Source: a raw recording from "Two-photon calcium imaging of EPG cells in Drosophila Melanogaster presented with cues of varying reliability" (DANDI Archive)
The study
The authors image EPG head-direction (compass) neurons in head-fixed Drosophila walking on an air-supported ball, with a bright stripe on a 360-degree LED panorama and/or wind as direction cues. They ask how cue reliability shapes the head-direction signal and how cues are combined and learned.

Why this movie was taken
One of many recordings across flies and cue conditions; not chosen for what it shows. Adult female fly 61, 60D05/GCaMP7f; EPG neurons in the protocerebral bridge, which runs across the frame; each half maps the full circle of directions. GCaMP7f brightens with calcium. Top: fluorescence, mean of 12 planes. Bottom: same view, rise above each pixel's 20th percentile in this clip; leftover brain movement can also show. Closed loop (cue follows the fly's turns): stripe alone until 19.8 s, then wind alone. Ball heading, sampled every 1.5 s: constant 0-15 s, changing from 16.5 s (93 degrees at 22.5 s, -28 at 24 s), constant from 45 s. 183 frames, 0-59.48 s, about 0.33 s apart, each averaging 3 volumes; rigid motion correction, smoothing, fixed contrast; rotated, possibly mirrored; scale not recorded.

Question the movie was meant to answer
Where in the bridge is EPG activity, and does its position, width or brightness change with the fly's turning or the cue switch?

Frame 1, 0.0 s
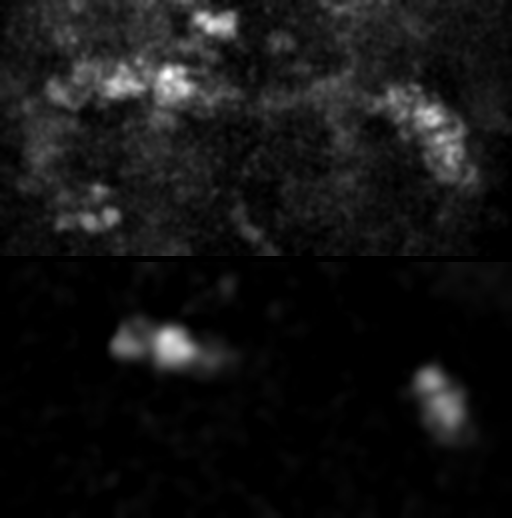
EPG neurons are the fly's compass cells. Each has dendrites in the ellipsoid body, a ring where neighbouring wedges represent neighbouring directions, and sends an axon to one glomerulus of the protocerebral bridge. Other work shows that local excitation and broad inhibition sustain a single bump of activity in the ring. Turning signals push that bump round, while ring neurons carrying visual and wind input anchor it through plastic inhibitory synapses. Because EPG axons split between the two bridge halves, one ring bump should appear here as two, shifting in the same direction along the bridge. The experiment asks whether this pair follows the fly's turns, and whether it holds its shape and strength when wind replaces the stripe.

The compass is now holding one heading, with ball heading constant and the stripe in view. GCaMP7f reports raised calcium in one cluster per half: one partway along its arm, strongest toward the midline, the other well out on the lateral arm. This asymmetry about the midline fits a repeated rather than mirrored map. Each cluster spans a few glomeruli, while the medial bridge between them is quiet, probably held down by inhibition. Bright spots off the bridge barely rise above baseline, so they are probably resting fluorescence in cell bodies or other neurites.

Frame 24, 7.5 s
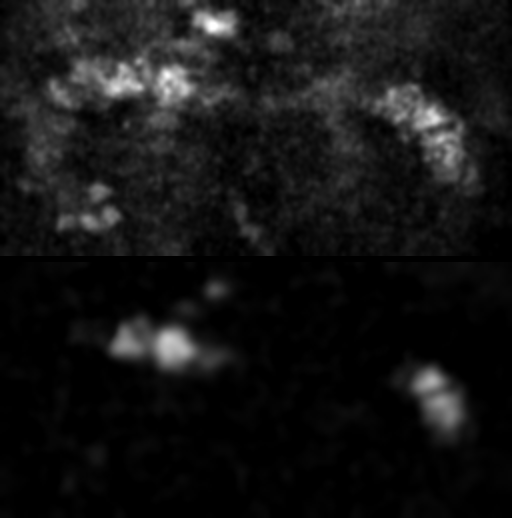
The EPG network is still holding the same heading. Both active clusters stay over the same glomeruli for 7.5 s, each still a few glomeruli wide, while the medial bridge between them remains quiet. GCaMP7f signal decays within about a second after firing stops, so calcium this steady means the cells are being driven continuously. Recurrent excitation balanced by broad inhibition probably supplies that drive. With the ball heading constant, little turning input should be pushing the bump, and the stationary stripe may also be pinning it; this interval cannot separate the two.

At the end there is a hint of a small shift within the first cluster, where activity rises on the lateral side as the peak dims slightly. The second cluster fades along its lateral arm between about 6.2 and 7.5 s, but the unlabelled edge of the field beside it brightens and the tissue around it dims at the same moments, so moving tissue is probably veiling that arm. Only the first half therefore offers evidence of a shift, far less than one glomerulus, and it could be flicker.

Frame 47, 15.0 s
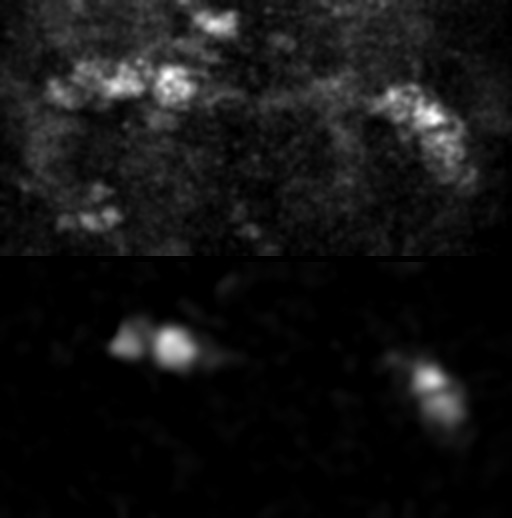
The compass still holds the same heading, and its two activity clusters have not left their glomeruli or clearly changed width after 15 s of constant ball heading. Within each cluster the balance wavers: in the first the lateral glomerulus slips back relative to its neighbour, and in the second the lateral arm fades around 12-13 s and then recovers. The second half's fade comes as the edge of the field beside that arm brightens, so it is probably tissue movement passing over that arm rather than a change in firing. What remains is flicker within fixed glomeruli, with no matched step in both halves such as a rotating bump should produce. The small shift suggested at 7.5 s did not continue and was probably flicker too.

The quiet medial bridge fits continued inhibition away from the bump. With the stripe in view and no ball turning, this stable state is a baseline for the coming turn, but it cannot show whether the stripe or the network's own recurrence holds the bump.

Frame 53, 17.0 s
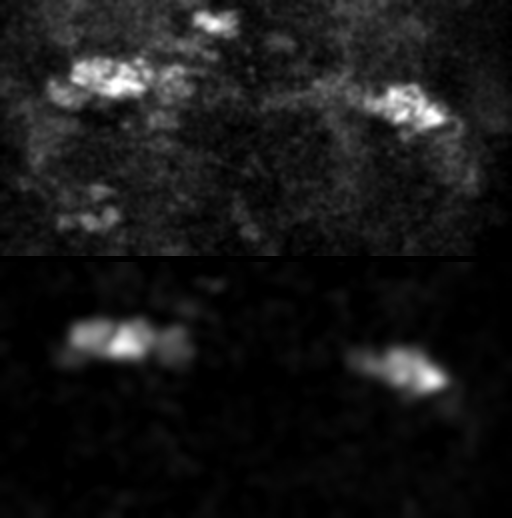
The compass is now updating: the EPG bump has started to rotate as the fly begins to turn, with ball heading reaching 19 degrees by 16.5 s. After holding until about 16.3 s, both clusters move by roughly one glomerulus within about 0.7 s. In one half calcium falls in the medial glomerulus and rises laterally; in the other it leaves the lateral arm and spreads medially. Unlike the earlier flicker, both moves run the same way along the bridge, as a repeated map predicts.

PEN neurons probably drive this: in other work, turning excites them more in one bridge half, and their offset projections push the ring bump sideways (PMC5440168). The stripe is also moving in closed loop, so visual input may contribute. Dim signal left in the vacated glomeruli is probably decaying calcium or GCaMP7f, so the broader cluster need not mean a wider bump.

One half loses nearly half its signal at 16.3-16.7 s, then recovers in its new position. The unlabelled edge of the field brightens and much of the tissue around that arm dims together with it, so movement of overlying tissue as the fly starts to move, rather than unequal EPG drive, is the better explanation.

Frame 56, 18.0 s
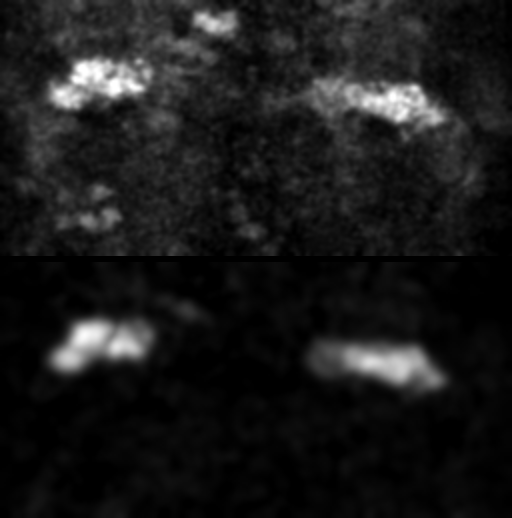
The compass keeps rotating the same way, and the EPG bump advances by roughly another half to one glomerulus as ball heading reaches 44 degrees. The clusters barely move until 17.3 s, then shift over the next two frames. In one half, calcium drains from the medial glomerulus and builds at the lateral end of the cluster; in the other, the peak leaves the lateral tip while activity recruits a new glomerulus toward the midline. The two halves move in step, as expected if both read out one ring bump.

The slow-then-fast pace probably reflects turning in bouts, with PEN drive rising and falling, but ball heading sampled every 1.5 s cannot confirm this. The EPG population is also more active than while the fly stood: summed signal in each half is about 1.6 times its resting level, mainly because more glomeruli are lit while the peaks rise less. Slow calcium and GCaMP7f decay, plus averaging across volumes, can leave the trailing glomeruli lit; stronger drive during movement is the other likely cause. The stripe is still on, so this shift and strengthening precede the cue switch and cannot be caused by it.

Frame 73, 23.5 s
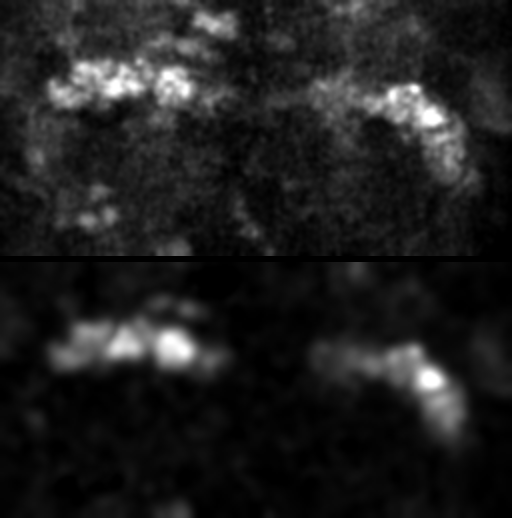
The compass wavers around the cue switch, steps forward again, then reverses and swings back rapidly. The EPG bump edges forward by 19.3-19.6 s, slips back about half a glomerulus in both halves by 20.3 s, just after the stripe goes off at 19.8 s and the wind comes on, and regains the ground by 20.9 s, strengthening at the lateral end of one cluster and the medial end of the other. The slip could be a small back-turn or the loss of the stripe's pull; ball samples of 50 degrees at 19.5 s and 65 at 21.0 s cannot decide. The bump then persists to 22.9 s, undimmed and spread over more glomeruli than at rest. The stripe is therefore not needed to sustain it over these seconds; recurrence and wind input are both candidates.

By 23.5 s the first cluster has recruited a more medial glomerulus, while the other has spread down its lateral arm. Both halves now move opposite to the earlier rotation, as ball heading swings from 93 degrees at 22.5 s to -28 at 24 s, so reversed PEN drive is the likely cause. Vacated glomeruli still glow, either from decaying calcium or from cells still firing. Faint new off-bridge signal suggests some brain movement.

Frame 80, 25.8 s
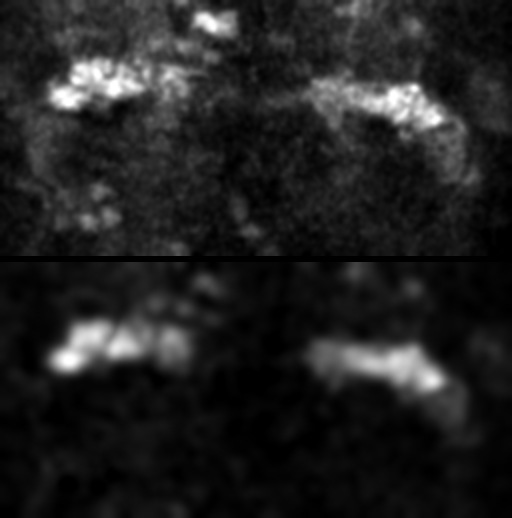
The compass settles briefly after its reversal, then swings back the other way. From 23.5 to 25.5 s the EPG bump stays near its new position, strongest in the medial glomerulus of one cluster and on the lateral arm of the other. These are the glomeruli it occupied at the start, now about 20-30 percent brighter than when the fly stood still. Trailing glomeruli remain lit through 24.8 s and dim at 25.2 s. Because they stay bright for over a second, decaying calcium alone is unlikely, and some of those cells were probably still firing, so the active region is probably broader than at rest.

Between 25.5 and 25.8 s calcium rises sharply at the first cluster's lateral end as its medial glomerulus dims, while the second cluster leaves its lateral arm and spreads medially. Both move in the original direction. The brightest glomerulus changes by two or more places, but the centre of activity moves less than one, because several glomeruli share it.

Ball heading goes from -37 degrees at 25.5 s to 6 at the next sample, so a turn driving PEN neurons is the simplest cause, though a wind-driven contribution is not excluded. Frame averaging hides whether the bump slid or jumped. Either way, the bump moves coherently in both halves without the stripe.

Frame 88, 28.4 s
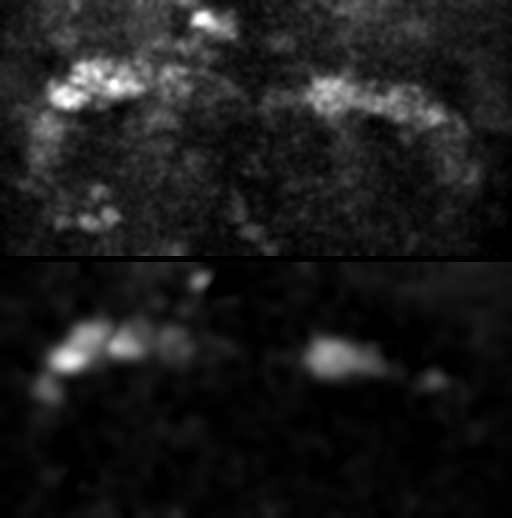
The compass swings back and forth, then steps forward again in the original direction. Through 26.8 s the EPG bump holds the position it reached at 25.8 s. By 27.1-27.5 s it has reversed by about half a glomerulus: one cluster regains its medial glomerulus while the other shifts its peak down the lateral arm. At 28.4 s the first is strongest at its lateral end and recruits a further lateral glomerulus, while the second is strongest in its most medial glomerulus.

Alternating PEN drive from left and right turns probably explains the reversals, although unstable wind anchoring could contribute. Ball heading runs from -37 degrees at 25.5 s to 6 at 27.0 s and 33 at 28.5 s, which fits the overall forward movement but is too sparse to show the brief retreat.

The second cluster loses its lateral arm unusually fast at 28.1-28.4 s, but the surrounding tissue dims on that side and the unlabelled edge of the field brightens at the same time. Moving tissue is probably veiling that arm, so its emptying overstates the step and says nothing firm about bump strength. The first half, which is not veiled, still shows a real rotation of roughly two-thirds of a glomerulus.

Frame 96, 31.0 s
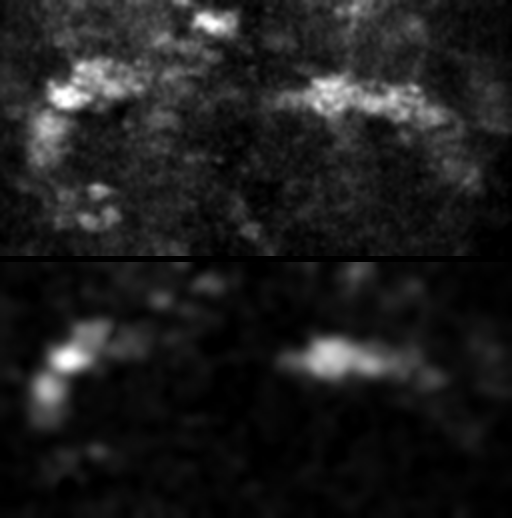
The compass completes its step in the original direction, falls partly back, then advances again to the farthest point yet. By 29.4 s the EPG bump is centred on the first cluster's lateral glomeruli and has brightened at the second's medial end. The second cluster's lateral tail reappears from 29.1 s without a matching retreat in the first, as the tissue veiling that side clears, so its emptying was largely not neural.

At 30.1 s medial glomeruli reactivate in the first cluster while the second spreads down its lateral arm, and this lasts to about 30.7 s. By 31.0 s both have swung back: the first fills its far lateral arm, and the second reaches a glomerulus nearer the midline.

These swings follow the ball, whose heading falls from 33 degrees at 28.5 s to 17 at 30.0 s and is 24 at 31.5 s, so alternating turns driving PEN neurons are the probable cause. The relation between bump and ball has changed, however: heading is only about 20-25 degrees, yet the bump now lies beyond where it stood at 93 degrees. Drift under wind, or a different anchoring of the map to wind than to the stripe, could each produce this offset. Clusters widen and their peaks flatten during the retreat, either a genuinely broader bump or rapid swings blurred by averaging and calcium decay.

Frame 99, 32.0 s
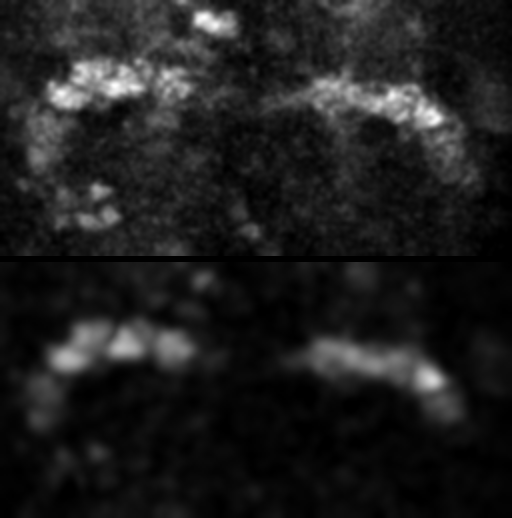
The compass pauses at its far position, then swings back quickly against the original direction. At 31.4 s the EPG bump is compact and slightly brighter, with its trailing glomeruli dimmer. This shows that the network can still form a narrow, strong bump under wind alone, so the earlier broadening was not a lasting loss of focus.

At 31.7 s calcium begins to rise weakly in the first cluster's medial glomeruli and at the second's lateral end. By 32.0 s the first has strongly recruited two medial glomeruli while its lateral arm fades, and the second's peak has jumped to its lateral shoulder. The glomeruli stay in place as activity passes between them, so brain movement is not the main cause.

A turn reversing PEN drive is probable; a wind-driven correction is possible. Both clusters now look longer and flatter, probably because decaying calcium and frame averaging combine old and new positions, although a transiently wider bump remains possible.

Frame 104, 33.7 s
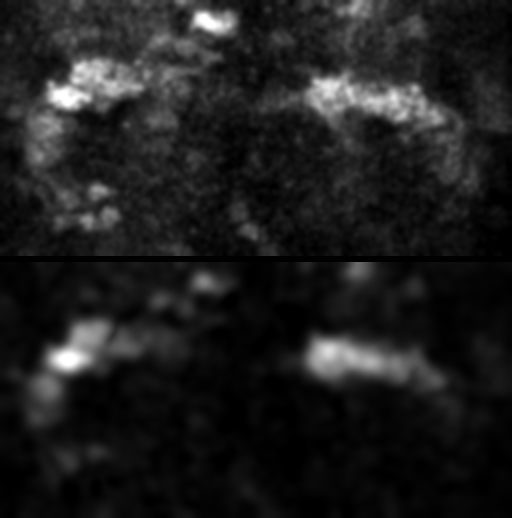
The compass briefly finishes its backward swing, then rotates again in the original direction, this time as a gradual slide. At 32.4 s the EPG bump is still far back, with the first cluster's medial glomeruli strong and its lateral arm faint. From 32.7 s the most medial glomerulus dims first and its neighbour follows, mainly by 33.7 s, while a lateral glomerulus brightens steadily and the lateral arm begins to recover. In the second cluster, activity drains from the lateral arm and shoulder and builds at the medial end.

This ordered handover over about 1.3 s favours a bump passing through neighbouring headings rather than jumping. A slower turn driving PEN neurons is the probable cause, though gradual wind-driven correction remains possible. The first cluster sharpens and strengthens as its trailing cells fall silent, so its flattening at 32.0 s was temporary. The second stays elongated, so the narrowing is not equally clear in both halves; residual calcium or slight brain movement may contribute.

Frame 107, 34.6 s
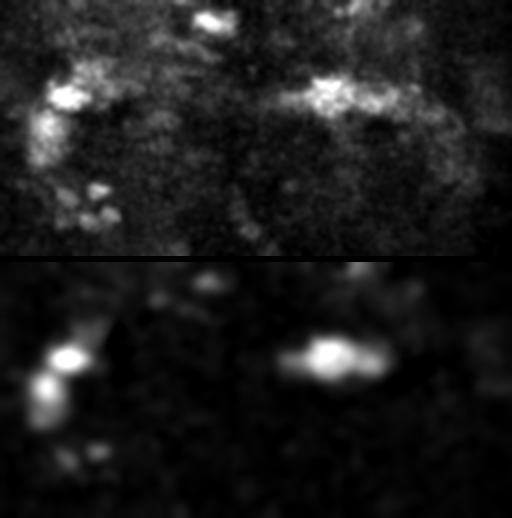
The compass keeps rotating in the original direction and condenses into a compact, strong bump. The change is slight until 34.0 s, largest by 34.3 s, then slows. In the first cluster, medial glomeruli fade as calcium builds down the lateral arm beside a glomerulus that stays bright throughout. The second cluster loses its lateral shoulder, strengthens medially and recruits a glomerulus nearer the midline.

A continuing turn driving PEN neurons is probable; a wind-driven correction remains possible. Both clusters now shorten and brighten together, so the second's elongation at 33.7 s was temporary. Probably the trailing cells' calcium has decayed while recurrent excitation reinforces the new position. Broad inhibition, which other work attributes partly to Delta7 neurons in the bridge, could suppress the rest. Wind alone therefore again accompanies a focused bump, close to the far position of 31.4 s, but this does not show that wind anchors it.

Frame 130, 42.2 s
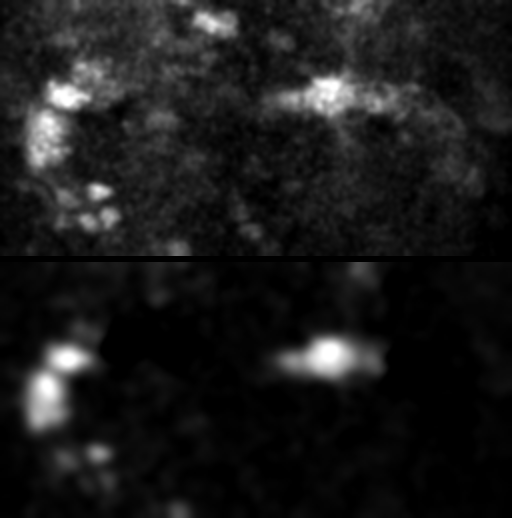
The compass advances to a new far point, swings back by nearly a glomerulus, then returns slowly in the original direction. By 36.3-36.6 s the EPG bump has moved farther than at any time before: the first cluster's lateral arm is at its brightest as its medial glomerulus falls, and the second cluster's medial tip strengthens as its lateral shoulder fades. By 37.3 s this has reversed, with the lateral arm dimmed, the medial glomerulus bright again and the second cluster spread laterally. From then to 42.2 s the bump creeps forward again: the medial glomerulus fades, the lateral arm refills, and the second cluster drops its lateral shoulder and regains its medial end. One glomerulus in the first cluster stays bright throughout.

The ball moves the same way at each stage: 44 degrees at 36.0 s, 2 at 37.5 s, then 18, 22 and 33 by 42.0 s. Turning input through PEN neurons is therefore the simplest cause of both the quick swing and the slow return, which far outlasts GCaMP7f decay and so reflects EPG firing itself. The bump ends at about its 36.6 s place, somewhat beyond those of 31.4 and 34.6 s, so similar headings now recall similar positions while the fly has wind alone. That fits wind anchoring, but good self-motion integration would do the same. Both clusters end compact and strong some 22 s after the stripe went off.

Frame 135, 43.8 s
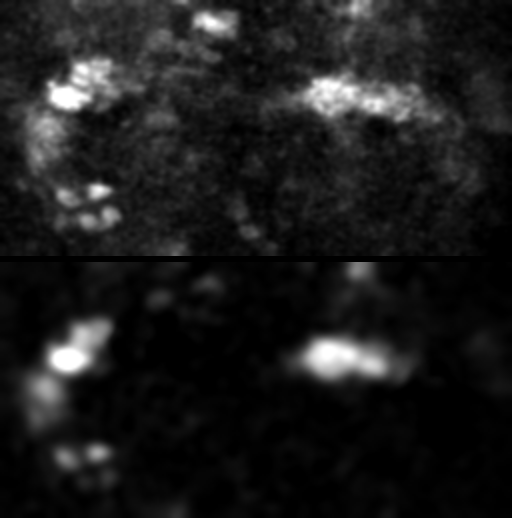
The compass leaves its far position and slides back against the original direction by about half a glomerulus. The EPG bump stays nearly in place until about 42.8 s, as the first cluster's lateral arm begins to dim. Most of the shift follows between 43.1 and 43.8 s: that arm fades while the medial glomerulus fills, and the second cluster recruits its lateral shoulder as its medial tip weakens. In each cluster one glomerulus stays bright throughout, so the old and new bump positions overlap and activity is probably handed to neighbouring EPG cells rather than jumping.

A modest turn reversing PEN drive is likely, since ball heading falls from 33 degrees at 42.0 s to 16 at 43.5 s. Part of the second cluster's lateral recovery is not neural, because tissue movement dims that side and its surroundings at 42.5-42.8 s; the first half carries the evidence for the shift.

Two discrete spots below the lateral arm brighten to about 43 s and then dim. The brighter spot trails the neighbouring lateral glomerulus by roughly a third of a second, as it also did around 36.6 s. They are probably EPG cell bodies tuned to this heading, whose calcium lags that of the axon.

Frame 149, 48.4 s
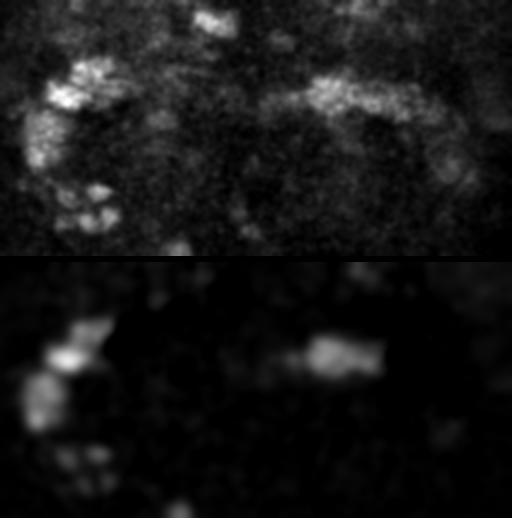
The compass weakens as the fly stops turning, then drifts slowly in the original direction. By 44.4 s the peak of the EPG bump has begun to dim in both halves, finishing the backward slide, and it goes on falling for several seconds. Ball heading is constant at 12 degrees from 45 s, yet from about 46 s the first cluster's lateral arm gradually refills as its medial glomerulus fades, and the second cluster loses some lateral activity, a shift of about a third of a glomerulus.

The resting place is the striking point. The ball has come back to within 12 degrees of its opening heading, but the bump sits about three glomeruli away from where the stationary fly held it under the stripe. The map's offset from the ball has therefore changed since the stripe was lost, through accumulated drift, different anchoring by the wind, or both.

In other work EPG bump amplitude rises with turning speed (PMC5440168), so lost movement drive probably explains the dimming. The later drift is hard to attribute to PEN-driven turning; network drift or slow wind-driven correction is more likely, though small turns between samples could be missed. The second cluster's abrupt lateral cutoff at 48.4 s is not a narrowing: the tissue around that arm dims too, as moving tissue veils it.

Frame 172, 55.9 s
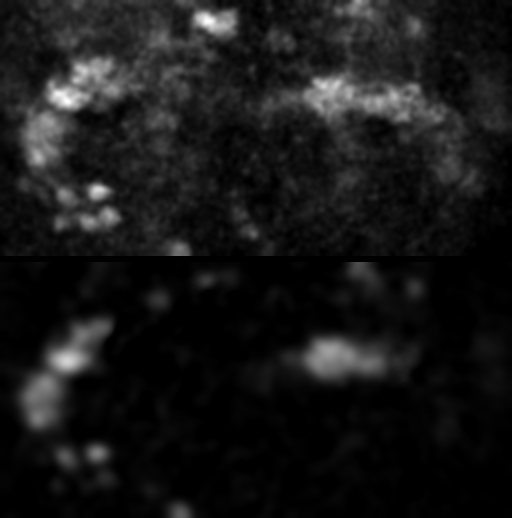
The compass now holds one heading under wind alone, with ball heading constant. EPG activity stays over the same glomeruli in both bridge halves for 7.5 s, so the slow drift seen after 46 s did not continue. The first cluster's medial glomerulus dims slightly around 51 s as the second loses some lateral signal, then both largely recover. This wavering is no larger than flicker, so I would not call it an update of heading.

GCaMP7f would have faded within seconds without firing, so these cells are still being driven, probably by recurrent excitation. Steady wind may also pin the bump, but with no turn to test the anchor, the two cannot be separated. The bump stays dimmer than during turning, which fits reduced movement-related drive. The second cluster's lateral tail is back by 49.7 s, then drops out again at 54.9-55.2 s and returns by 55.9 s. The first cluster does not change at those moments and the tissue around the second dims with it, so these brief losses are tissue movement over that arm, not the bump narrowing.

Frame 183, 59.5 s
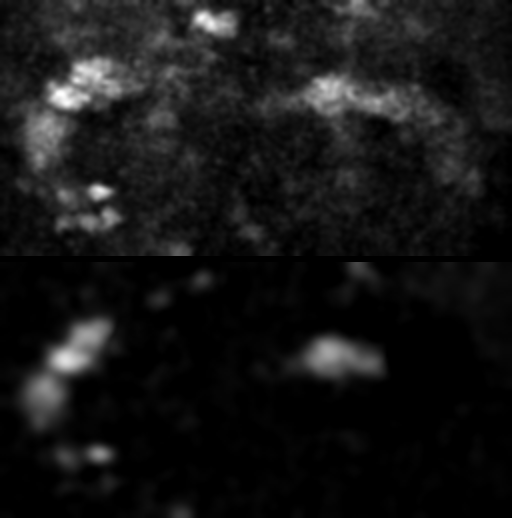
The compass is still holding roughly one heading under wind alone, but the EPG bump weakens, broadens and shifts slightly. At 56.2-56.9 s the peak falls by about a quarter in both halves while faint activity appears in glomeruli on the trailing side, medially in the first cluster and down the lateral arm of the second. The peaks then partly recover, but through 58.8 s the first cluster's medial side stays raised as its lateral end slowly fades, and the second cluster keeps its extra lateral signal. The two halves therefore move together, by less than half a glomerulus against the original direction, as a repeated map predicts for a small real drift of the bump.

With ball heading constant, PEN-driven turning is unlikely, though a small movement between samples could be missed. A brief fall in drive that lets recurrence loosen its grip, followed by network drift, is the more plausible reading. At 59.2-59.5 s the second cluster loses its lateral signal while the first does not follow, but the surrounding tissue dims on that side too, so tissue movement rather than a split between the halves explains it. The bump has persisted without the stripe for nearly 40 s, though this stationary period cannot show whether wind or recurrence holds it.

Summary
EPG neurons encode heading as one bump in the ellipsoid-body ring, copied into both bridge halves. Other work indicates that recurrent excitation and broad inhibition sustain it, PEN neurons rotate it during turns, and cue inputs anchor it through ring neurons. With the stripe in view and ball heading constant, two clusters held their glomeruli from 0 to about 16.3 s. They then rotated together, advancing nearly two glomeruli by 18.0 s as the ball turned about 44 degrees, and the summed signal rose about 1.6-fold. Around the switch to wind at 19.8 s the bump slipped back about half a glomerulus, recovered by 20.9 s, and reversed by 23.5 s as ball heading swung from 93 to -28 degrees. Repeated back-and-forth shifts followed, some quick and others gradual (32.7-33.7 s and 37.3-42.2 s), with focused bumps at 31.4, 34.6, 36.6 and 42.2 s. The bump dimmed from 44.4 s as turning stopped, drifted slightly, and held roughly one heading until 59.5 s. It ended about three glomeruli from its starting place although the ball was only 12 degrees from its starting heading.

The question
Largely answered for this fly. Activity forms one cluster in each half. Position follows turning: from 15 to 45 s, changes in ball heading and in bump position between samples agree well (correlation about 0.8). The absolute relation does not hold: by 31 s the bump at about 24 degrees lay beyond its place at 93 degrees. The bump did not collapse at the cue switch. Brightness rose when turning began, under the stripe, and fell after turning stopped, under wind, so it follows movement rather than the cue; in two other flies of the dataset, EPG signal also fell during stretches of constant ball heading. Activity spread over more glomeruli during rapid swings (23.5-33 s), partly through calcium decay and averaging, though compact bumps under wind (36.6, 42.2 s) show that wind alone does not force a broad one. Repeated brief losses of the second cluster's lateral arm (16.3-16.7, 28.1-28.8, 42.5-42.8, 48.4-49.0, 54.9-55.2 and 59.2-59.5 s) come from tissue movement, since surrounding tissue dims too.

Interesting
1. The offset between compass and ball shifted by about three glomeruli, nominally near 135 degrees, mostly between 22.5 and 34 s, after the stripe was lost. I am confident of the shift, but not whether wind set a new anchor or integration errors accumulated. Compare stripe-to-wind switches with stripe-to-darkness, using continuous ball data, and test whether the offset returns with the stripe.

2. Two spots below the first cluster's lateral arm roughly doubled between 0 and 42 s, while neighbouring spots rose less than a third. The brighter one trails the nearest lateral glomerulus by about 0.3 s, so both are probably EPG cell bodies tuned to that heading. Confidence is moderate. Trace their neurites, or check each spot's tuning over full turns.

3. With ball heading constant, the bump drifted by about a third of a glomerulus after 46 s, and between 56.2 and 58.8 s it dimmed, broadened and slid slightly the other way in both halves. This could be network drift when drive is low. Confidence is moderate for the shifts and low for the cause. Compare stops with wind on, wind off and darkness.

